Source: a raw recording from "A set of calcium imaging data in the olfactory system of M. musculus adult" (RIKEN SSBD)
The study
Two-photon GCaMP imaging in living adult mice of sensory neurons, their axon terminals in olfactory bulb glomeruli, and mitral/tufted cells. The collection compares activity during nasal airflow (natural breathing, artificial sniffing or continuous flow) and during odors at several dilutions. Narrow strips are scanned at about 28 Hz to follow single sniff cycles.

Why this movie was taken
It is one odor trial of many, not chosen for its content. A tracheotomized mouse, with artificial sniffing (one cycle per 0.6 s, inferred), gets butyric acid 1:100 (inferred from the label) for 12 s. Onset is not recorded; about 55 s is inferred from signal timing in sampled trials of this series, so the end would be near 67 s. GCaMP3 reports calcium in mitral/tufted cells, probably dendrites in glomeruli (inferred). Both panels show the same 473 x 24 µm strip, 0.66 µm per displayed pixel. Top: fluorescence (gray). Bottom: dF/F against the 48-53 s mean, blurred 4 µm; black no change, red +30%, yellow +80%, white +150% or more, blue -25%, cyan -50%. Frames are 0.109 s apart, each averaging 3 scans, from 48.0 to 75.8 s of an 81 s recording. No motion or bleaching correction.

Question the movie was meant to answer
Does calcium in these cells change with odor or sniff cycle, and if so where, when and in which direction?

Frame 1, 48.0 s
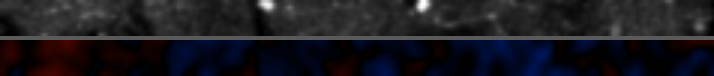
Mitral and tufted cells carry the olfactory bulb's output. Each typically sends one apical dendrite into a single glomerulus, where axons of sensory neurons sharing one odorant receptor release glutamate onto it. Periglomerular and granule cells inhibit these outputs, so an odor can raise calcium in some cells and lower it in others. Airflow alone can also drive them, because in other work many sensory neurons respond to mechanical pressure. Here the tracheotomy separates breathing from nasal flow, and a pump probably supplies a sniff every 0.6 s; butyric acid should arrive near 55 s and test what odor adds to that rhythm.

For now the cells are most likely in their pre-odor state. GCaMP3 outlines a dim, fine-textured neuropil, probably interwoven dendrites, with a few thin processes and two compact bright profiles, which may be small somata or thick dendrites cut across. The dark gaps could be vessels or borders between glomeruli. Calcium sits close to baseline: slightly above it in the neuropil at one end of the strip, including the close-up, and slightly below it in patches across the middle. These weak differences could reflect sniff phase, spontaneous activity or noise, and one frame cannot separate them.

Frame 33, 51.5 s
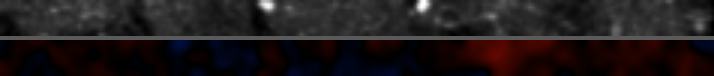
Before odor, mitral/tufted dendrites are already being driven in step with the artificial sniff, probably by airflow on mechanosensitive sensory neurons. Around the branching thin processes beside the second bright profile, GCaMP3 swings by roughly 10% and peaks at 48.5, 49.1, 49.6, 50.3, 50.9 and 51.5 s, once every 0.6 s. The neuropil at the opposite end of the strip beats at the same rate, slightly less strongly. In other work, nasal airflow alone entrains bulb activity, mainly through the pressure sensitivity of sensory neurons (PMC8007577).

The rest of the neuropil, including the stretch between the bright profiles, hardly joins in, so the rhythm belongs to particular regions, as expected if only some glomeruli receive airflow-sensitive input. Movement is an unlikely cause, because the two bright profiles neither shift nor brighten with the sniff. Traces of odor in the carrier air could contribute. The swings return to baseline on every cycle, so the cells remain near rest, with no sustained response or suppression yet.

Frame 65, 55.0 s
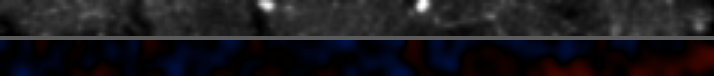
The sniff keeps driving the same two sets of mitral/tufted dendrites, and there is no odor response by 55.0 s. The branching patch and the opposite end of the strip go on peaking together at 52.0, 52.7, 53.2–53.3, 53.9 and 54.4–54.5 s, returning to or slightly below baseline between beats. The beats vary in size: at the opposite end they reach about +6% at 52.0 and 52.7 s but only +2–4% afterward, as airflow-driven input might from cycle to cycle.

Slower changes ride underneath. The neuropil beyond the branching processes sinks to about -5% near 53 s and climbs to about +5% at 53.9 and 54.5 s. The neuropil between the bright profiles drifts 2–4% below baseline from about 53 s, with only a faint rhythm. Spontaneous input or slow baseline drift could explain these shifts, and none lasts long enough to call inhibition. Near the inferred onset a missing odor response is unsurprising, because delivery, synaptic drive and GCaMP3's rise all add delay.

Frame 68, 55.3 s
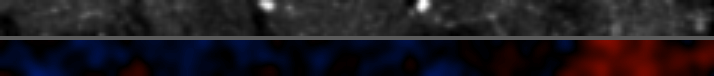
Mitral/tufted dendrites are still beating with the airflow, and odor drive is not yet distinguishable. The branching patch rises to about +7% at 55.1 s, most at its node, and is back at baseline by 55.3 s. That is the next beat of its 0.6 s rhythm, arriving on schedule after 53.9 and 54.5 s, so neither an odor nor a shift of focus is needed to explain it.

The neuropil at the far end, beyond the branching processes, behaves differently. It climbs over about 90 µm from +2% at 55.0 s to about +9% at 55.3 s, when the airflow rhythm should be falling. Dendrites sharing one glomerulus's input would rise together like this, and the timing fits the inferred onset. However, the same end wandered by up to roughly 8–14% before odor in three other trials of this field, so a spontaneous rise is equally possible. The remaining neuropil sits 1–3% low, within its earlier range, so suppression is not established.

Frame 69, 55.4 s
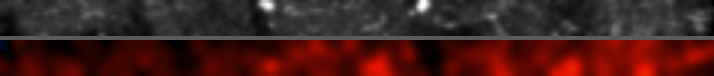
Mitral/tufted dendrites along most of the strip are now activated almost together, in the first change clearly larger than the airflow beats and slow drift. Within about 0.1 s GCaMP3 goes from slightly below baseline to about +13–15% between the bright profiles and around the branching processes, with spots near +30%. The far end, already about 9% up, reaches about +17%. The opposite end and the neuropil before the first bright profile rise least, to about +6%. The dark gap beside the second bright profile stays near baseline, as expected if it holds few labelled dendrites.

Butyric acid arriving with a sniff would do this by driving several glomeruli at slightly different delays and strengths. The rise starts before the next airflow beat would peak. In three other trials of this field, the first rise came earlier or later together with that trial's sniff rhythm, which fits odor carried in on a sniff. Movement in focus is a weaker explanation, because the bright profiles keep their position.

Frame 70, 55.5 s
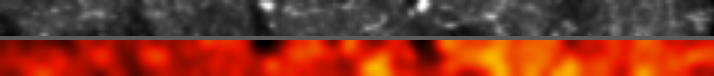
Mitral/tufted dendrites along nearly the whole strip are now strongly activated, probably by the first sniff carrying butyric acid. In about 0.1 s GCaMP3 climbs from roughly +6–17% to +23–47% averaged over regions, with spots near +60%, well beyond any airflow beat. The gain is steepest around the branching processes (+13% to +47%). The far end reaches about +37% and the neuropil between the bright profiles about +35%. The neuropil before the first profile (+26%) and the opposite end (+23%) lag by roughly 0.05 s.

A strip this long probably crosses several glomeruli, so recruitment this broad fits a fairly concentrated odor driving many receptor types, with strength and delay differing between glomeruli. The cores of both compact bright profiles and their adjoining dark gaps change little, which argues against a general brightness change. The profiles may belong to unresponsive cells, or their indicator may be near saturation. The fine dendrites hold their positions while brightening, so focus movement is a minor contributor at most. No suppression is visible.

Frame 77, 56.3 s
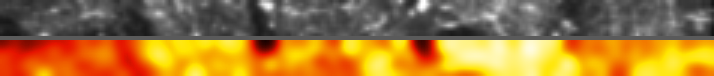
Mitral/tufted dendrites are now following the sniffs that carry butyric acid. The first surge peaks at 55.7–55.8 s, activity sags at 55.9 s in every domain, and a second rise peaks at 56.3 s. These beats are about 0.6 s apart and continue the airflow rhythm seen before odor, with several times the amplitude. Around the branching processes calcium goes from +83% to +74% and on to +109%. GCaMP3 decays too slowly to empty between sniffs, so each odor-laden sniff adds to the last.

The build-up also separates the strip into domains. Around the branching processes, a stretch of about 80 µm reaches roughly +110–130%, ending where the far end begins, which stays near +70%. The domain before the first bright profile climbs mainly on the second sniff, from about +48% to +75%. The opposite end, beyond it, reaches only about +41%. Probably these are glomeruli with different receptor input. The bright profiles' cores remain near baseline.

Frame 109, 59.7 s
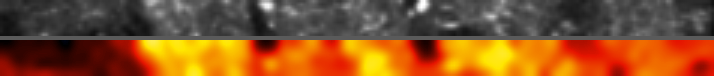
Mitral/tufted dendrites are firing with each odor-laden sniff while their overall activity adapts at different rates in different domains, although the odor should still be flowing until about 67 s. Every 0.6 s calcium rises and falls, by about 28% around the branching processes, 17% between the bright profiles and 9–12% elsewhere. The beats are not simultaneous: the neuropil between the profiles peaks about 0.05 s before the branching-process domain and 0.1 s before the far end, an order that recurs in three other trials. Glomeruli therefore keep different phases within a sniff.

The opposite end fades first, from about +41% to about +10%. The domain before the first profile reaches about +92% at 56.9 s, holds near +80%, and has begun to decline. The branching-process peaks shrink from about +109% to +80%. The far end climbs to about +85% at 57.0 s, then falls to about +40%. Such unequal decline is unlikely to come from odor supply alone. Sensory-neuron adaptation is a likely part, since it explains most habituation of glomerular responses elsewhere (PMC4585128); inhibition may contribute.

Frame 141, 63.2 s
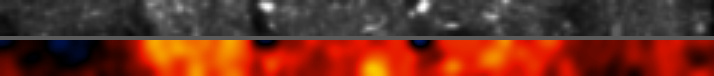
Mitral/tufted dendrites still beat with every sniff but are driven less strongly overall, well before the inferred odor end. Averaged over sniffs, the branching-process domain falls from about +63% to +53%, while each sniff still moves it by about 24%. The far end loses more, from about +47% to +22%, and the domain before the first bright profile goes from about +73% to +57%. Adapting sensory input could do this; in other work, glutamate input onto mitral/tufted dendrites itself adapts over successive inhalations, by amounts that differ between glomeruli (PMC8059884).

The domain before the first profile beats less regularly than its neighbours. It sags with them to about +58% at 60.3 s, then stays near +70–76% until 61.1 s through a moment when the others dip. Variable drive in its cells could explain this single missed trough.

At 62.4–62.6 s the tissue jerks by about 4 µm and settles within 1 µm of its old position, which explains the new dips at both bright profiles. Small below-baseline patches at the weakly responding end are no larger than drift.

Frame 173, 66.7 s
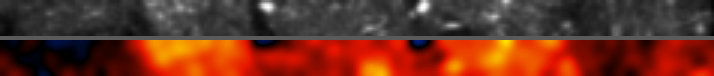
Mitral/tufted dendrites have largely stopped losing calcium and are held at a lower plateau by the continuing sniffs. The branching-process domain averages about +53% early and +46% late, but it never rests there: each sniff carries it from about +35–40% to +60–70%. So butyric acid still delivers a strong pulse of input every 0.6 s after 10 s of exposure, and adaptation has trimmed the mean level more than the beat. The neuropil between the bright profiles and the far end beat in step, more weakly.

Slower changes are local. The domain before the first bright profile drops from about +56% to +37% at 64.8–65.0 s, within half a sniff, then climbs back to about +54% at 66.6 s. Its neighbours do not share this, so a change in that glomerulus's drive is more likely than a change in odor supply. The far end averages about +20%, with larger beats at 64.7 and 65.9 s.

The weakly responding end is almost back at baseline. One patch there averages about 3% below it, too little to call suppression. No odor-off change is visible yet.

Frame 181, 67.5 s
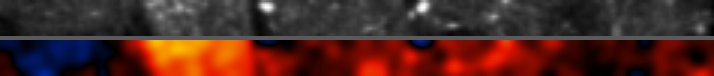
Mitral/tufted dendrites across most of the strip are now losing calcium together, probably as butyric acid supply ends. The branching-process domain makes one more beat, peaking at about +54% at 67.0–67.1 s. It is the twentieth since the first odor-laden sniff, as a 12 s exposure with a 0.6 s cycle would give. Calcium then falls smoothly, frame by frame, to about +18% by 67.5 s, already well below any earlier trough. The neuropil between the bright profiles drops from about +37% to +13%, and the far end from about +20% to +7%. A fall spread over 0.4 s, with a time constant near half a second, fits calcium and GCaMP3 clearing after input stops; no movement is needed.

The domain before the first bright profile does the opposite: it sags to about +33% at 66.9 s, then returns to about +48% by 67.4–67.5 s. Its cells are still being driven.

The weakly responding end sinks from about +4% to -4%, with one patch near -10%. Loss of its remaining drive could explain this; active inhibition is possible but not shown.

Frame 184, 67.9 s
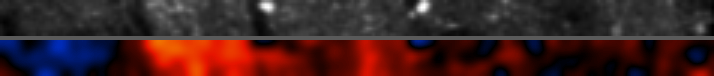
Mitral/tufted dendrites in most domains have now missed a sniff, so butyric acid has probably stopped driving them. The next beat was due near 67.6–67.7 s, but the branching-process domain only sinks, from about +18% to +5%, without a pause. The far end eases from about +7% to +4%, and the neuropil between the bright profiles holds near +13%. The smooth fall fits clearance of calcium and GCaMP3.

The domain before the first bright profile is the exception. It stays at about +48% until 67.7 s, through the time of the missing beat, then falls to about +33% by 67.9 s. That fall is no deeper than its ordinary troughs between sniffs, so it may still be receiving sniff-timed input; one drop cannot show that its drive has ended.

The weakly responding end settles at about -7%, with patches near -14%. It reached this level as its small odor response ended, which suggests that its resting drive is now lower than before odor. A slight displacement left by the earlier jerk could add to local patches.

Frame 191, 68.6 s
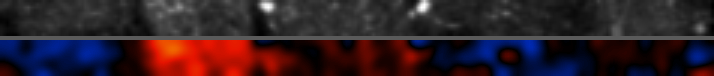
Mitral/tufted dendrites in the holdout domain, before the first bright profile, are being driven again by the sniff while the other domains keep relaxing. Their calcium climbs from about +34% at 68.0 s to +55% at 68.2 s, with spots above +70%, then sinks to about +28% by 68.6 s. The peak arrives when the sniff rhythm predicts it, so the preceding fall was a trough between sniffs. Residual butyric acid held near its sensory neurons would explain drive that outlasts the odor in one glomerulus only. The sharp borders and flat neighbours argue against a shared focus shift.

The branching-process domain slips to about 5% below baseline from 68.4 s and shows no beat at 68.2 s, although it beat with airflow alone before odor. The weakly responding end, at about -8 to -10%, has lost its beat as well. Weaker airflow-driven input after a strong odor would lower both the mean and the rhythm; a small tissue shift would not be expected to remove the rhythm. Sensory adaptation is a likely cause, but inhibition could contribute.

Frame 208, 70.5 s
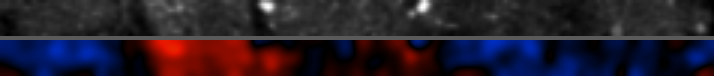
Mitral/tufted dendrites in the holdout domain are still being driven with the sniff more than 3 s after the inferred odor end, in weakening pulses. Calcium peaks at about +30% at 69.4 s and again at 70.0 s, 0.6 s apart, with troughs near +19–20% at 69.1 and 69.7 s, and it eases to about +18% by 70.5 s. The pulses are two to three times larger than this domain's faint beat before odor, in this trial and three others of the same field. Airflow alone is therefore a poor explanation; butyric acid washing slowly off its sensory neurons, or longer-lasting receptor activation, fits better.

The weakly responding end and the branching-process domain stay about 7–9% and 5–8% below baseline, and their airflow beats have shrunk to a third or less of their size before odor. Those dendrites are probably receiving less resting input, perhaps because their sensory neurons are adapted. In other work, suppressed mitral/tufted calcium is nearly always matched by reduced glutamate input (PMC8059884). The far end and the neuropil between the bright profiles sit near baseline.

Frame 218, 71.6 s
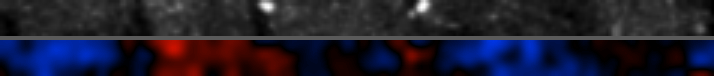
Mitral/tufted dendrites in the holdout domain are still slowly losing calcium, now more than 4 s after the inferred odor end, so the drive that remains is weak and fading. The domain eases from about +18% at 70.5 s to +15% at 70.9 s, makes one small beat to about +20% at 71.1 s, close to its sniff schedule, and drops to about +10% by 71.6 s. This decline over several seconds is much slower than the half-second clearance in the branching-process domain after odor, so lingering input, not the indicator, sets its pace.

The weakly responding end sinks slightly further, to about -9 to -12%, and the branching-process domain stays about 5–10% low, with faint beats at 70.7 and 71.2 s. Nearly every part of both domains lies below baseline, whether or not it is next to an edge, which displaced tissue alone would not produce. Part of the branching-process deficit may still be slow loss of baseline signal, because that domain also drifted down a little before odor. The far end shows only flicker.

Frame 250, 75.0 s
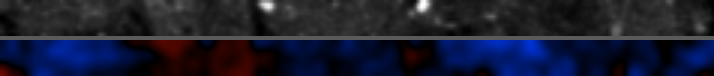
Mitral/tufted dendrites in the holdout domain have nearly returned to rest, about 8 s after the inferred odor end. Calcium there fluctuates at about +9–18% until 73.4 s, with small peaks at 72.4 and 73.1 s, dips to +5% at 73.8 s, makes one larger pulse to about +20% at 74.3 s, and is back near +4% at 75.0 s. These peaks are about one or two sniffs apart, as expected if occasional sniffs still bring effective input.

Airflow is beginning to pace the branching-process domain again: it lies about 6–12% below baseline but makes small beats near 73.1, 73.6, 74.2 and 74.8 s, about 0.6 s apart. Its rhythm is still roughly half its size before odor. The weakly responding end stays about 7–12% low, also with a faint beat. Recovery of airflow drive after odor adaptation would look like this. The bright profiles are now almost back in place, so displaced tissue no longer explains these deficits well. The far end and the neuropil between the profiles also sit about 3% low, an amount that slow bleaching could produce.

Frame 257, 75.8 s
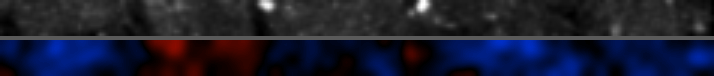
Mitral/tufted dendrites are back to being paced by airflow alone over this last 0.8 s, a little more than one sniff. The branching-process domain rises from about -11% at 75.1 s to -7% at 75.4–75.5 s and falls to -11% at 75.7 s; the weakly responding end follows with a smaller swing. This is one beat of the 0.6 s rhythm, smaller than before odor and riding on a lower level. The holdout domain, now only about 3–7% above baseline, shows a similar small rise at 75.5–75.6 s.

Across the trial, butyric acid raised calcium from its first effective sniff and drove twenty beats, in domains with different strengths, phases and decay times, probably reflecting different receptor input and adaptation. Sniff coupling is present before, during and, more weakly, after odor. The branching-process domain and the weakly responding end finish about 8–10% low with a reduced airflow beat, which fits weakened sensory drive. Slow bleaching may account for part of the lower level, but hardly for the smaller beat.

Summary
Mitral/tufted dendrites receive glutamate from sensory axons in glomeruli, while local interneurons restrain them. Before odor, two parts of the strip already beat with the 0.6 s sniff, by about 7–10%, probably through airflow on sensory neurons. From 55.4 s, probably with the first sniff carrying butyric acid, calcium rose along nearly all the neuropil. Twenty sniff-locked beats followed, the last at 67.0–67.1 s. Domains, probably glomeruli, differed: the branching-process domain reached about +110% on the second sniff and settled near +50%, beating by about 25% each sniff; the domain before the first bright profile (the holdout) reached about +92%; the far end fell from about +85% to +20%; the weakly responding end faded from about +41% almost to baseline. Sensory adaptation probably sets much of this decline. After odor most domains cleared with a time constant near 0.5 s, but the holdout pulsed and decayed over about 3 s. The branching-process domain and weakly responding end stayed about 8–10% low, with a weakened airflow beat.

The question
Answered yes for both odor and sniff. Calcium rises with odor: the change at 55.4–55.5 s far exceeds the earlier swings, lasts twenty sniffs and recurs in three other trials of this field, where onset shifts with that trial's sniff phase. No blank-air trial was compared, so odor as the cause is very likely rather than proven. Sniff coupling is clear: regular 0.6 s peaks appear before odor in the branching patch and the opposite end, and during odor in every domain, while the bright profiles do not move with the rhythm before odor. During odor the neuropil between the bright profiles peaks about 0.05 s before the branching-process domain and 0.1 s before the far end, in all four trials. Decreases appear only after odor (68.6–75.8 s). They recur in all four trials and outlast the displacement left by a jerk at 62.4–62.6 s. Bleaching may add to them, more so in the branching-process domain.

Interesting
1. The airflow beat of the weakly responding end and branching-process domain shrank to a third or less just after odor and only partly recovered by 75 s, alongside a lower calcium level. Odor may adapt the same sensory neurons that airflow drives; elsewhere, suppressed mitral/tufted calcium usually reflects reduced glutamate input, with little evidence for lateral inhibition (PMC8059884). Confident of the smaller beat, unsure of the cause. Imaging sensory axons in the same glomeruli, then blocking GABA receptors, would separate adaptation from inhibition.

2. The holdout domain kept pulsing with the sniff after butyric acid ended, two to three times more strongly than before odor, in all four trials. Its receptors may retain the odor or stay active. Fairly sure of the persistence, unsure of the cause; measuring odor washout and imaging its sensory axons would test this.

3. Glomeruli kept different phases within each sniff throughout the odor. Moderately sure, because the lags are shorter than one frame but agree across trials; scanning at full rate, at several dilutions, would show whether phase follows odor identity or concentration.

